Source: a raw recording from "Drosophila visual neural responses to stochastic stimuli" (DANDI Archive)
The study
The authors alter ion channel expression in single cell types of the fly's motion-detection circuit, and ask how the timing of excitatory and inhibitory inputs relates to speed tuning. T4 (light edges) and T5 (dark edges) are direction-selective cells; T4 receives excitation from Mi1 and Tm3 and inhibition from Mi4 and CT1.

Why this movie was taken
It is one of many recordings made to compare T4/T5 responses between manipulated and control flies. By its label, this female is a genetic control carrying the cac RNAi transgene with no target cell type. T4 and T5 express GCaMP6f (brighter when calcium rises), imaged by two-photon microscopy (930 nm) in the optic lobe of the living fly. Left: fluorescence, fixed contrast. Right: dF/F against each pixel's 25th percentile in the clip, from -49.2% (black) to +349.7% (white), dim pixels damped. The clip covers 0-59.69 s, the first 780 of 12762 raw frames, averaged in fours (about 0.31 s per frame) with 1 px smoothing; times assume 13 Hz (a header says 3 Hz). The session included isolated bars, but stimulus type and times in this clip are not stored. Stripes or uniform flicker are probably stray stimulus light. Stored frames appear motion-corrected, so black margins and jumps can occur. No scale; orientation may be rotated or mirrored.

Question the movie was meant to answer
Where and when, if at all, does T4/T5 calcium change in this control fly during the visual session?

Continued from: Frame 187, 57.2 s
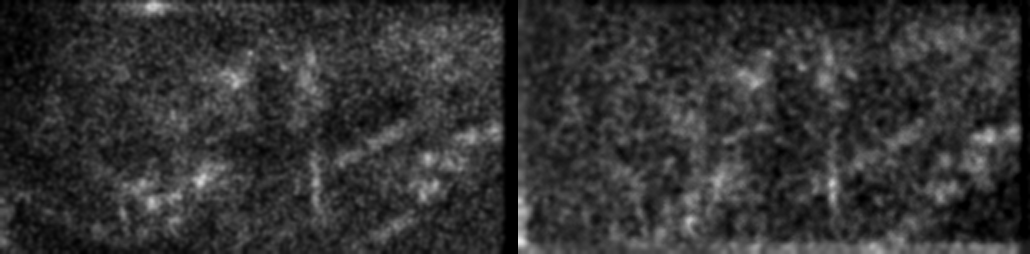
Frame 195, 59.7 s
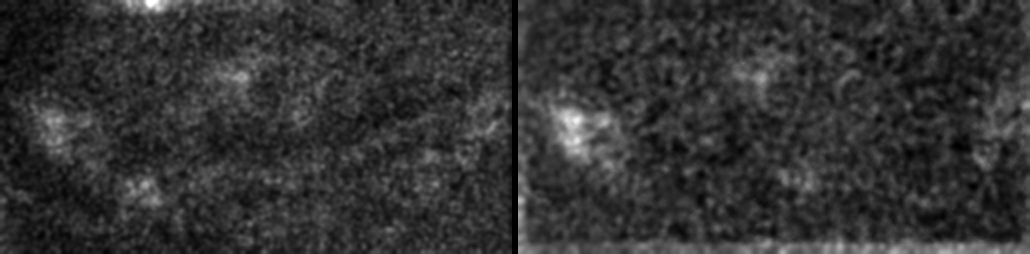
T4/T5 calcium peaks in several layers or compartments, then drains almost everywhere before a separate group fires. By 57.5-58.2 s slanted bands in the upper and middle neuropil and clumps at the far side have strengthened in place. This makes calcium entry a better explanation than the focus shift I raised at 57.2 s, although the upper compact spot still moves slightly. The thin process fades as the bands peak, so it probably belongs to earlier-driven cells.

By 58.5-58.8 s the outer part of the middle band weakens while terminals or neurites at its inner end become very bright, suggesting inward recruitment. By 59.4 s only that end and the upper patch remain clearly raised.

At 59.7 s a group beyond the lower compact spot brightens abruptly, having been faint at 59.4 s. A widespread response followed about 2.5 s later by this opposite-side group recalls 8.6-11.1 s, so a repeated stimulus sequence is plausible. The clip ends before showing whether a sweep follows, and spontaneous activity remains possible.

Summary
T4 and T5 neurons compare signals from neighbouring points in space, so an edge moving in the preferred direction depolarizes each retinotopic group in turn, admits calcium and brightens GCaMP6f. The population was mostly quiet at first, with weak local rises and a clearer one at 7.7 s. A widespread response followed in several layers or compartments at 8.3-9.8 s. Calcium then swept along an arc four times. Two sweeps ran outward, passing the lower compact spot and moving away from it, at 11.1-14.5 s and 23.7-26.2 s. Two ran inward, toward the spot and past it, at 32.6-35.7 s and 45.8-47.7 s. A separate outer group was active at 33.5-35.4 s and again at 36.6-37.2 s. A second widespread rise at 57.2-58.8 s, with bands where the first had been, was followed at 59.7 s by the same group that had begun the first sweep 48.6 s earlier. Between bouts local calcium fell to near baseline, although one site flickered for several seconds. Background light rose and fell evenly with the bouts, even in tissue with almost no indicator, so it probably comes from the display.

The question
Answered for where and when, not for which stimulus. T4/T5 calcium clearly changes, in local groups and layer-like bands, during recurring bouts separated by rest. The cluster at 12.9 s, the sweep at 23.7-24.9 s, the two groups at 34.5 s and the cluster by the compact spot at 47.1 s show this, against the quiet field at 5.2 s. Three other control flies respond at nearly the same times, and in each the activity order across the imaged field is opposite in bouts 1-2 and 3-4. Spontaneous waves are therefore unlikely, and a shared sequence of moving edges or bars is the best explanation. The movie cannot name the stimulus, separate T4 from T5, or identify layers. All durations depend on the assumed 13 Hz. Without stimulus times or a comparison with manipulated flies, it cannot test speed tuning or whether the RNAi is silent.

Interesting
1. The outward and inward sweeps cross the same stretch of arc in slightly different, parallel strips, the inward ones lying on the side toward the upper neuropil. In other work T4 and T5 cells preferring front-to-back and back-to-front motion end in adjacent lobula plate layers [PMC5582866], so these may be two such layers. The offset is measured, the identity a guess. Imaging with layer landmarks would test it.

2. Background light rises around the first and third sweeps and falls around the second and fourth. Since T4 responds to light edges and T5 to dark ones, the pairs may be mainly T4 and T5 responses at the same retinotopic positions. I am moderately sure of the light changes and less sure of the cell types. The stimulus log, or driver lines for T4 or T5 alone, would settle it.

3. Persistence depends on the event as well as the site. The 12.9 s cluster stayed raised for about two seconds and flickered until 18.5 s, but the same site cleared within 0.9 s after 24.9 s. The outer group rose a second time at 36.6 s after its main response had fallen. Renewed or longer input explains this better than slow calcium clearance alone, though focus shifts could contribute. Imaging voltage and calcium together at identified sites would separate these.

